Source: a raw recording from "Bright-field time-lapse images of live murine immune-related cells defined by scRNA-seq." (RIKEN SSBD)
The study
Single live mouse cells were filmed without labels, isolated by an automated cell picker and profiled by single-cell RNA sequencing, which gave each cell its type. One set covers three cell lines (T cell, leukemia, hematopoietic progenitor); the other covers primary peripheral blood mononuclear cells (CD4+ T, CD8+ T and B cells).

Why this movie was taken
It is one of many recordings in a collection pairing each cell's images with its sequencing-defined type. It was not chosen for any event and may be uneventful. The cell is a primary blood B cell. Greyscale bright field, one focal plane, Nikon Ti2-E inverted microscope, 20x objective; brightness is optical contrast and depends on focus, not a reporter. 30 frames, 1 min apart, 0 to 29 min. The field is a 32 x 32 µm crop, enlarged 4x to 400 x 400 px (0.08 µm per pixel), with one fixed contrast and no frames dropped or averaged. The crop is apparently re-centred on the cell in each frame (inferred), so travel cannot be measured. Any other cell is of unknown type. No treatment, stimulus or control is recorded; medium, temperature and substrate are unknown.

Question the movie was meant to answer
What do the outline, size, internal texture and optical contrast of this B cell look like over 29 min, and do they change?

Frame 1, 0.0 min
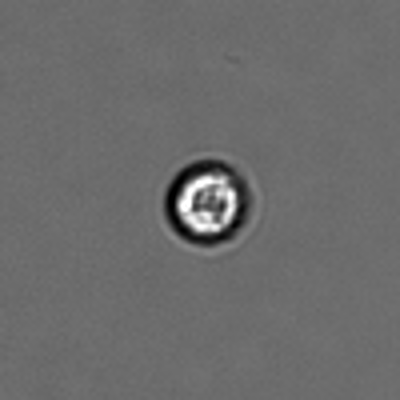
The cell is a primary mouse B cell from blood, identified by its transcriptome rather than by a stain. A circulating B cell is usually quiescent: a large nucleus with much condensed chromatin nearly fills it, leaving a thin cytoplasmic shell with few mitochondria and little ER. Beneath the membrane, cortical actin, anchored by ERM proteins and tensed by myosin II, holds the cell round and restrains diffusion of the B-cell receptor. Chemokine or antigen signalling can loosen that cortex, letting the cell polarise, crawl or spread. No stimulus is recorded here, so the movie probes how stable a single cell's shape and optical texture are over half an hour.

At the start the B cell is rounded and about 7 µm across, a size typical of small resting lymphocytes. Its smooth, almost circular margin shows no uropod, broad lamellipodium or large bleb, so the cortex is probably under fairly even tension. The margin is slightly weaker and less regular on one flank, which could be a small local protrusion or a slight tilt. Strong refraction at the edge suggests an intact, dense cell, though one frame cannot prove viability. The mottled centre probably combines chromatin and overlying organelles, but focus shapes this pattern too, so I cannot assign the patches to specific structures.

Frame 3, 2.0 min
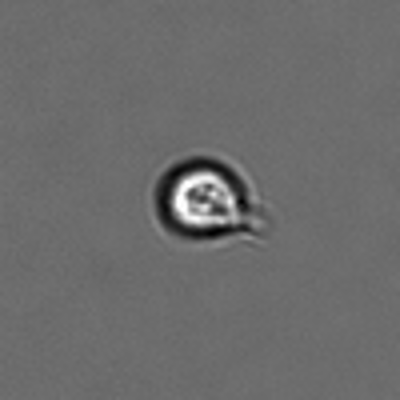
The B cell breaks its symmetry within a minute, so the even cortical tension I inferred at the start did not last. By 1 min one side has pushed out into a blunt bulge, making the cell a teardrop, with refractile interior extending into it. By 2 min that side has narrowed into a tapered tip with pale, thin extensions reaching roughly 2 µm beyond the dense body, while the opposite margin stays smooth and round.

The likely cause is local cortical weakening, with myosin-driven pressure filling the bulge and Arp2/3-driven actin assembly then forming thin ruffles or a small lamella. This is a guess, because actin is unlabelled. The low contrast of the extensions suggests that they hold little cytoplasm and exclude the nucleus. Retraction fibres at a rear are less likely: fixed marks in the background slide past the re-centred cell, showing that it moved about 3 µm and then 10 µm, broadly toward the protruding side. The medium may be carrying the cell, so its leading side need not be a crawling front. Such rapid, organised reshaping favours a living cell.

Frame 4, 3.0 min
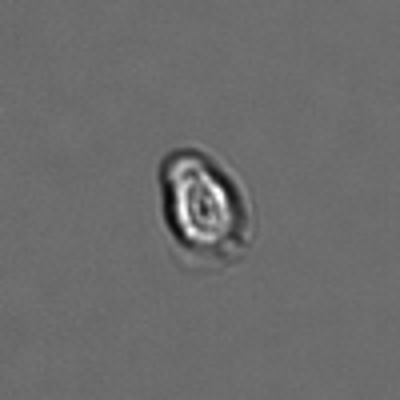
The B cell now takes on the elongated, two-ended shape of a crawling lymphocyte. Its rounded body has drawn out into a pear about 8-9 µm long and about 6 µm wide. Beyond the broader end, roughly where the thin extensions lay, a pale, fan-like fringe reaches out by 1-2 µm, with a small fold or ruffle at one corner. The opposite end, smooth and round a minute ago, has narrowed into a blunt knob.

The fringe looks like a lamellipodium, probably pushed out by branched actin, while RhoA-driven myosin squeezes the knob into a uropod. The cell moved about 9 µm in this minute, toward the fringe, so the fringe leads and the knob trails, as in crawling T cells, where the lamellipodium is in front and the microtubule-organising centre sits behind the nucleus in the uropod (PMC2808253). The mottled centre, probably mostly nucleus, sits in the broad part, leaving a separate small dark spot in the knob. Passive drift could still supply the movement, and some of the change in shape could be the cell rolling.

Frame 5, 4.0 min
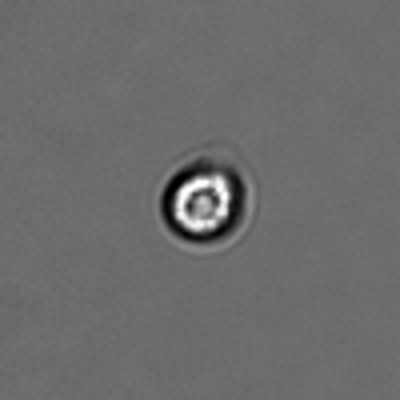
The B cell gives up its elongated shape within a minute, rounds up to about 7 µm, close to its starting size, and almost stops: it moves only about 2 µm, against about 9 µm in the minute before. The pear-shaped body, the blunt knob and the pale fringe beyond the broad end are gone, and that margin is now smooth. Cortical actomyosin has probably regained fairly even tension as the old protrusion's actin disassembled. The near-halt suggests a brief hold on the substrate rather than a loss of adhesion, although the flow around the cell could also have slackened. The stronger edge refraction fits a taller, more spherical cell, although a focus shift could add to it, and the pale centre ringed by dark patches may be lensing rather than rearranged organelles.

Rounding is not complete: a faint veil now extends 1-2 µm from roughly the side opposite the old fringe, beside a small ragged spot in the margin. This may be a new lamella, or the old one carried round as the cell rolled; one-minute sampling cannot separate these. Either way, the polarised shape seen at 3 min was brief, which fits exploratory polarisation better than sustained crawling.

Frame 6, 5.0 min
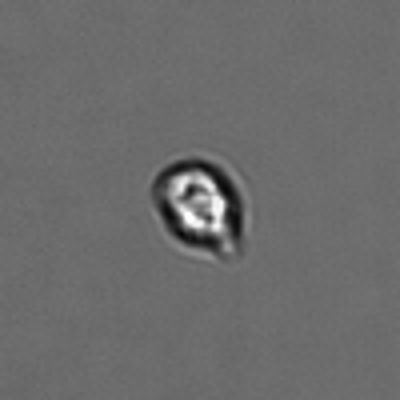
The B cell polarises again only a minute after rounding up. It has become a teardrop about 9 µm long and 6 µm wide, drawn to a narrow tip from a margin that was smooth at 4 min. The veil and ragged spot have gone from the other side, but the new tip rises on the same side of the cell as the 1-3 min protrusions. The protrusion is therefore transient while its site recurs. This second rounding-and-extension cycle supports brief polarisation with some memory of direction; the cortex probably alternates between even tension and local weakening or contraction, with actin turning over within a minute.

The interior narrows into the tip, which holds a small refractile spot, so it probably contains some cytoplasm and is not just a thin membrane sheet. The cell moved about 8 µm toward the tip, so a young, pressure-filled protrusion at the leading side fits better than a uropod squeezed out by myosin. The cell could also have rolled and brought an existing extension into profile. The central ring has broken into patches stretched along the new axis, which fits a deformed or lower body, though lensing prevents assigning them to the nucleus or organelles.

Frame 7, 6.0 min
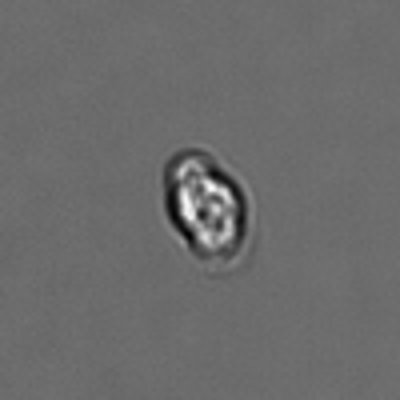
The B cell holds its new axis but reworks both ends, returning to something like the two-ended shape seen at 3 min. The body is now about 9 µm long and 6 µm wide. Where the narrow tip stood, the end has broadened and lost edge contrast, and a very faint fringe reaches about 1 µm beyond it. The tip was therefore more likely a young protrusion than a uropod; branched actin may now be spreading it into a thin lamella, although the cell could also have rolled.

The opposite, previously smooth end has pushed out a rounded lobe about 4 µm wide, set off by a shallow waist. Its weaker rim suggests a thinner region, but its patchy interior suggests cytoplasm with organelles rather than a clear, newly formed bleb. The cell moved about 11 µm in this minute, roughly toward the fringed end, so the fringe leads and the lobe trails, as at 3 min. Myosin contraction at the waist could therefore be shaping a uropod, though a pressure-driven protrusion is also possible. Polarity can thus persist for at least a minute, but whether the cell crawls or is carried remains open.

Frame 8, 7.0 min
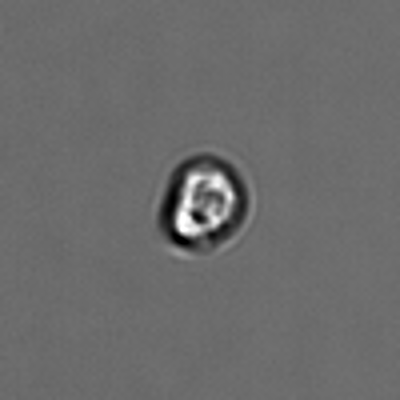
The B cell draws in both ends and partly rounds up again, so the axis held from 5 to 6 min did not outlast a couple of minutes. It shortens to about 8 µm and widens to about 7 µm; the lobe, its waist and the faint fringe are gone, and a dark, continuous rim covers most of the margin. Cortical actomyosin has probably pulled the lobe back into the body while the fringe's actin disassembled. Such quick loss weakens my uropod reading of the lobe and favours a transient protrusion, unless the cell has rolled to a more end-on view. The cell still moved about 12 µm in this minute, its longest step so far. Unlike the near-halt at 4 min, this rounding did not slow it, so passive drift probably supplies much of the movement.

Rounding is again incomplete: one flank stays flattened, and the end near the former fringe keeps a small weak spot in its rim, perhaps a thin patch of cortex or a remnant of the protrusion. The dark spot inside that end is larger and sharper than before. It may be an organelle or inclusion, but focus could account for it. This second collapse supports repeated exploratory polarisation.

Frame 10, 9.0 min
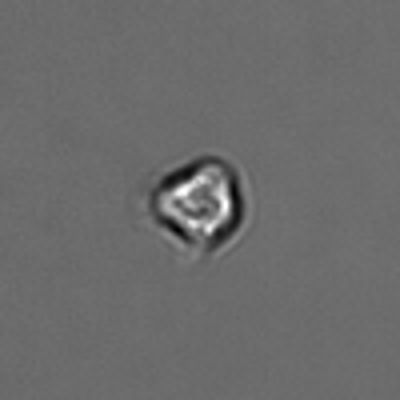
The B cell leaves its partly rounded state and becomes angular instead of choosing one axis. By 8 min it is a triangle with a narrow lobe at one corner, a pale tuft at another and a faint fringe along the opposite flank. By 9 min the lobe has blunted, the fringe has gone and a new blunt corner has formed, while the body stays 7-8 µm across. Several protrusions are probably competing, with the cortex taut along the straight flanks between them. Corners held by weak adhesions would look similar, and rolling remains possible.

At 9 min the tuft sits over a gap in the dark rim, close to the weak spot seen at 7 min. If these are one site, carried round by rolling, a thin patch of cortex or a small tether has outlasted the larger lobes. The sharp dark spot seen at 7 min is no longer recognisable by 9 min, so I now doubt it was a fixed inclusion.

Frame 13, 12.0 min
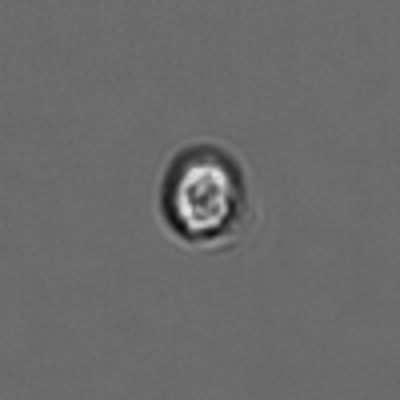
The B cell settles on one axis again and pushes out its most bleb-like protrusion so far. By 10 min the competing corners have merged into a blunt teardrop. At 11 min a smooth, rounded lobe about 3.5 µm wide bulges from the narrower end through a sharp neck, while the body is squeezed to about 6 µm wide. By 12 min the lobe is gone and the cell is an oval of about 7 by 8 µm.

The narrow neck and paler interior suggest that pressure from myosin contraction lifted membrane off the cortex, or burst through a weak patch. In other cells, a new cortex pulls blebs back within a minute or two (PMC4632591), which fits this timing. The body probably did not flow into the lobe, because the cell moved about 13 µm the opposite way in that minute, its longest step so far, although a small flow could hide within drift. With only one transient lobe, apoptotic blebbing seems unlikely.

The opposite end stays ragged from 9 to 11 min. It faces the direction of travel, so it is more likely a leading side with small ruffles than a tethered rear, and polarity may outlast individual lobes. By 12 min only a faint veil remains, on the neighbouring flank.

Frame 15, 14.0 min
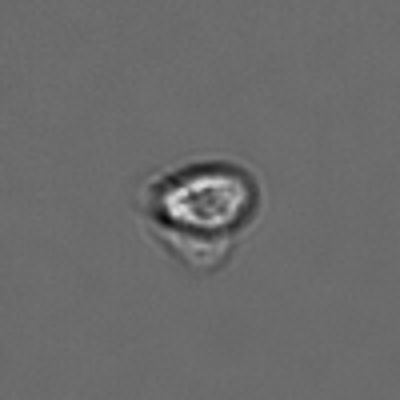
The B cell spreads its largest thin protrusion so far, then swings its dense body relative to it. By 13 min the body is a pear about 9 µm long, and the faint veil seen at 12 min has probably grown into a pale crescent reaching about 2 µm beyond the broad end, with a ragged corner beside it. By 14 min the body is again about 9 by 6 µm, but its long axis has turned by well over 45°. The thin sheet now lies along one flank as a triangle, while the narrower end is ragged with a faint fringe.

Low contrast and the absence of mottled interior suggest an actin-driven lamella that excludes the nucleus, rather than another bleb. The body may be turning toward the ragged corner while the lamella stays partly attached and folds or retracts. A rigid cell rolling would not easily change this arrangement, so rolling alone is less likely here. The small dark spot in the lamella could be a ruffle or vesicle.

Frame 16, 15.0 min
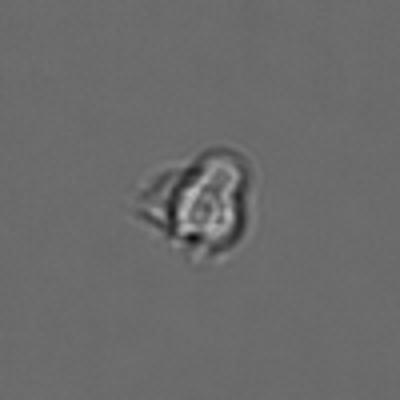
The B cell turns its long axis again, apparently by remodelling its outline rather than rotating as a unit. A smooth lobe about 4 µm wide, set off by a shallow waist, has pushed out from a flank that was smooth at 14 min, opposite the old thin sheet. That sheet has largely withdrawn, leaving a ragged tuft, a dark spot and a gap in the rim. Meanwhile the formerly narrow, ragged end now bears a thin triangular sheet reaching almost 3 µm.

The simplest reading is that branched actin spread a new lamella at the ragged end while the old one disassembled, and myosin pressure drove cytoplasm into the lobe. Mottled interior enters the lobe, so it is more than an empty membrane bulge. If the cell had simply rotated and carried its sheet round, the ragged end should have moved with it, which fits poorly.

The cell moved about 13 µm in this minute, toward the tuft and away from the lobe. The tuft is therefore probably a collapsing leading sheet and the lobe a trailing bulge, the same order of ends as at 6 and 11 min, rather than a tethered rear behind a leading lobe. The ragged corner suggested as a turning direction at 14 min instead became a side sheet.

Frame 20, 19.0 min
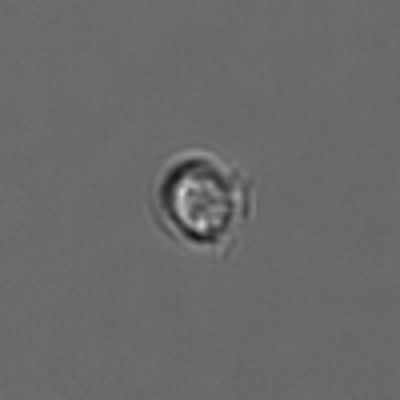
The B cell collapses its protrusions, re-extends along a similar axis, then abandons that axis. By 16 min it has lost the triangular sheet, tuft and lobe and become a stout oval of about 7 by 8 µm, with a bright inner ring probably from lensing by a taller region beside a thinner shelf. By 17 min it is about 9 µm long and smooth-sided. At 18 min a pale, blunt cap bulges from the end that bore the 15-min lobe, while a small tuft and dark spot appear on one flank.

Smooth lobes keep appearing at this trailing end (6, 11, 15 and 18 min), which hints at a lasting polarity of the cortex, although steady drift in one direction could impose it. Weak rim contrast suggests a thin cap, either a pressure-driven bleb or an actin sheet. By 19 min the cap is gone; the dense body is about 6 by 7 µm, and a thin crescent reaches 1-1.5 µm from the flank opposite the tuft, probably a new lamella. The cell veered partly toward that flank in the same minute, moving about 10 µm, so the crescent lies on the leading half. Part of the margin now has a pale outer halo with the dark rim inside it, a sign that the focal plane has shifted relative to the cell, so its weaker edge need not mean flattening.

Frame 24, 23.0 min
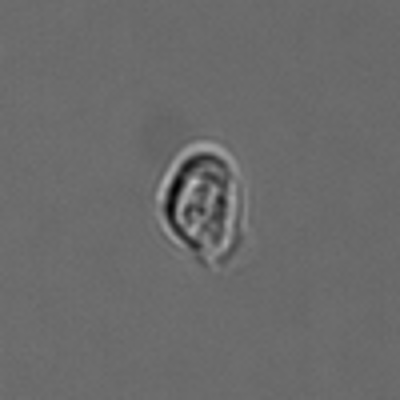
The B cell rounds up, then polarises again and keeps roughly that axis for at least a minute. By 20 min the 19-min crescent is gone and the body is nearly circular, about 7 µm across. At 21 min it turns angular with one weak-rimmed side, and by 22 min it is about 9 µm long, with a mottled lobe set off by a notch on one flank. At 23 min the notch has vanished, leaving a smooth, broad end on the lobe's side and a narrow, ragged tip opposite. The cell moved about 12 µm in that minute, toward the tip, so the lobe was more likely drawn back into the body by cortical contraction than filled by a forward step. The ragged tip leads and the smooth end trails, as in earlier cycles.

From 21 min a pale halo lies outside the dark rim along much of the margin, the reverse of the early minutes. The cell now sits at a different height relative to the focal plane, so rim strength can no longer be compared with the start. The pale, rounded shape beside the cell at 20 min is probably a defocused neighbour or particle, not a giant bleb: the cell's rim continues across its base, and fainter out-of-focus patches appear later, one separate from the cell at 22 min. Contact with the B cell cannot be established.

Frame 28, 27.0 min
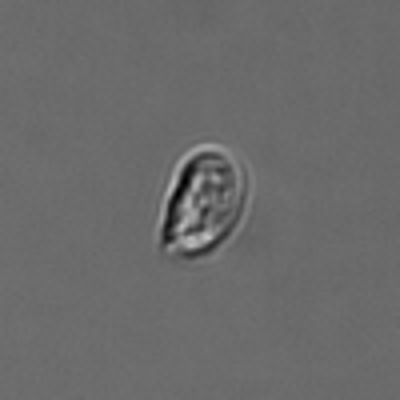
The B cell rounds up once more, then polarises step by step over about three minutes, less abruptly than in most earlier cycles. By 24 min the pear shape and ragged tip are gone, leaving a body about 7 µm across with a weak rim on one flank, so the polarised shape of 23 min again lasted only a minute or so.

At 25 min the cell is oval, with a thin crescent beyond one end. By 26 min a faint fringe about 1 µm wide borders that end and the adjoining flank, and a small ragged corner has appeared. This is probably an actin-driven lamella, though defocus may add to the parallel contours. By 27 min the corner has sharpened and the cell is a teardrop about 9 by 6 µm. The fringe has narrowed as a dark rim forms near it, so the body may have flowed into it, or it simply retracted.

The opposite end stays smooth and rounded from 25 to 27 min, suggesting some polarity persistence. Crescent, fringe and corner all lie on the side facing travel, and the cell moved about 15, 15 and 10 µm in these three minutes, among its fastest. The corner is thus more likely a young protrusion than a tethered rear, though the speed may be drift rather than crawling.

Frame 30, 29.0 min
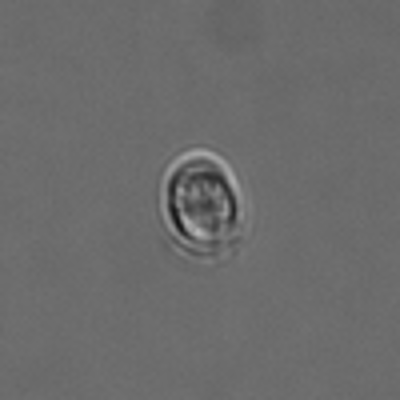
The B cell gives up its teardrop shape and rounds up within a minute, ending the film as it has behaved throughout. At 28 min the body is nearly circular, about 7 µm across, but a ragged tuft about 1.5 µm long stays near the former corner, over a gap in the rim. The tuft outlasted the body's withdrawal, so it looks like a protrusion caught while retracting. It still faces the direction of travel, which argues against a tether at the rear.

By 29 min the body is oval again, and a thin crescent, probably a new lamella, lies beyond the end that bore the tuft. A small ragged spot now sits beside it on the flank that carried the thin shelf at 28 min. Tuft and sheet have swapped order around the margin, which in-plane rotation alone cannot explain.

Over 29 min, outline and texture changed repeatedly without lysis or sustained blebbing. Single protrusions rarely lasted more than a minute or two, but most thin or ragged ones rose on the side facing travel and most smooth lobes on the opposite side. A weak polarity therefore outlasted each shape, whether set by the cell or by steady drift. The compact body kept returning to about 7 µm, consistent with a living cell reshaping its cortex without obvious growth, though volume was not measured.

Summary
This B cell repeatedly breaks and restores its symmetry. A lymphocyte's round shape depends on even tension in cortical actomyosin; local weakening, contraction or actin assembly can push out lobes and thin sheets. That machinery is inferred here, because nothing is labelled.

The cell began nearly circular, about 7 µm across, at 0 min, and had tapered with thin extensions by 2 min. It was pear-shaped at 3 min, rounder at 4 min and a 9 by 6 µm teardrop at 5 min. After partial rounding at 7 min it became triangular (8-9 min), pushed out a bleb-like lobe at 11 min, and bore its largest thin sheets at 13-15 min. It rounded or shortened again at 16, 20, 24 and 28 min, with new protrusions between, and ended oval with a thin crescent at 29 min. Each shape held for only about one to three minutes, but polarity was not random: most thin or ragged protrusions faced one way and smooth lobes the other. Fixed background marks show the cell travelling that first way, about 240 µm net at a median of 10 µm per minute. Round lymphocytes elsewhere in the collection travel in nearly the same direction, so much of this is probably passive drift rather than crawling.

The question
The movie answers the question partly. Outline clearly changes: round at 0 min, teardrop at 5 min, angular at 9 min, fringed at 19 min and oval at 29 min. Size shows no obvious trend, since the compact body returned to about 7 µm at 20, 24 and 28 min, but a projected outline does not give volume. The mottled interior also changes between frames, though patches cannot be assigned to nucleus or organelles. Edge contrast does not merely weaken: from about 21 min it reverses along much of the margin, with a pale halo outside the dark rim. This points to a changed height relative to the focal plane and cannot be read as flattening. One plane and one-minute sampling leave height and fast events unresolved. This cell is not typical of the set: it was clearly elongated in about two-thirds of frames, whereas two other blood B cells measured alike were so in a tenth or fewer.

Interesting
1. The cell repeatedly polarised and rounded up, with compact shapes at 4, 7, 12, 16, 20, 24 and 28 min. This could reflect an excitable actomyosin cortex or failed adhesion. I am confident of the shape changes but unsure of regularity or cause. Faster imaging with an actin reporter, with and without myosin II or Arp2/3 inhibition, on adhesive and non-adhesive surfaces, would test this.

2. Rounded lobes (11, 15 min) and thin sheets (13-15, 19 min) both appeared, suggesting that pressure-driven and actin-driven protrusion coexist. My confidence is moderate for two forms, low for two mechanisms. Membrane and actin co-imaging would show whether lobes start without cortical actin.

3. The cell's longest reach lay on the side facing travel in 19 of 25 scored frames. The cell may have a persistent front, or drift may orient its protrusions; confidence is good for the bias, low for its cause, because minute-by-minute coupling between heading and protrusion was weak and rounding did not consistently slow the cell. Stopping or reversing the flow, with inert beads as drift markers and interference reflection to show contact, would separate crawling from carriage.

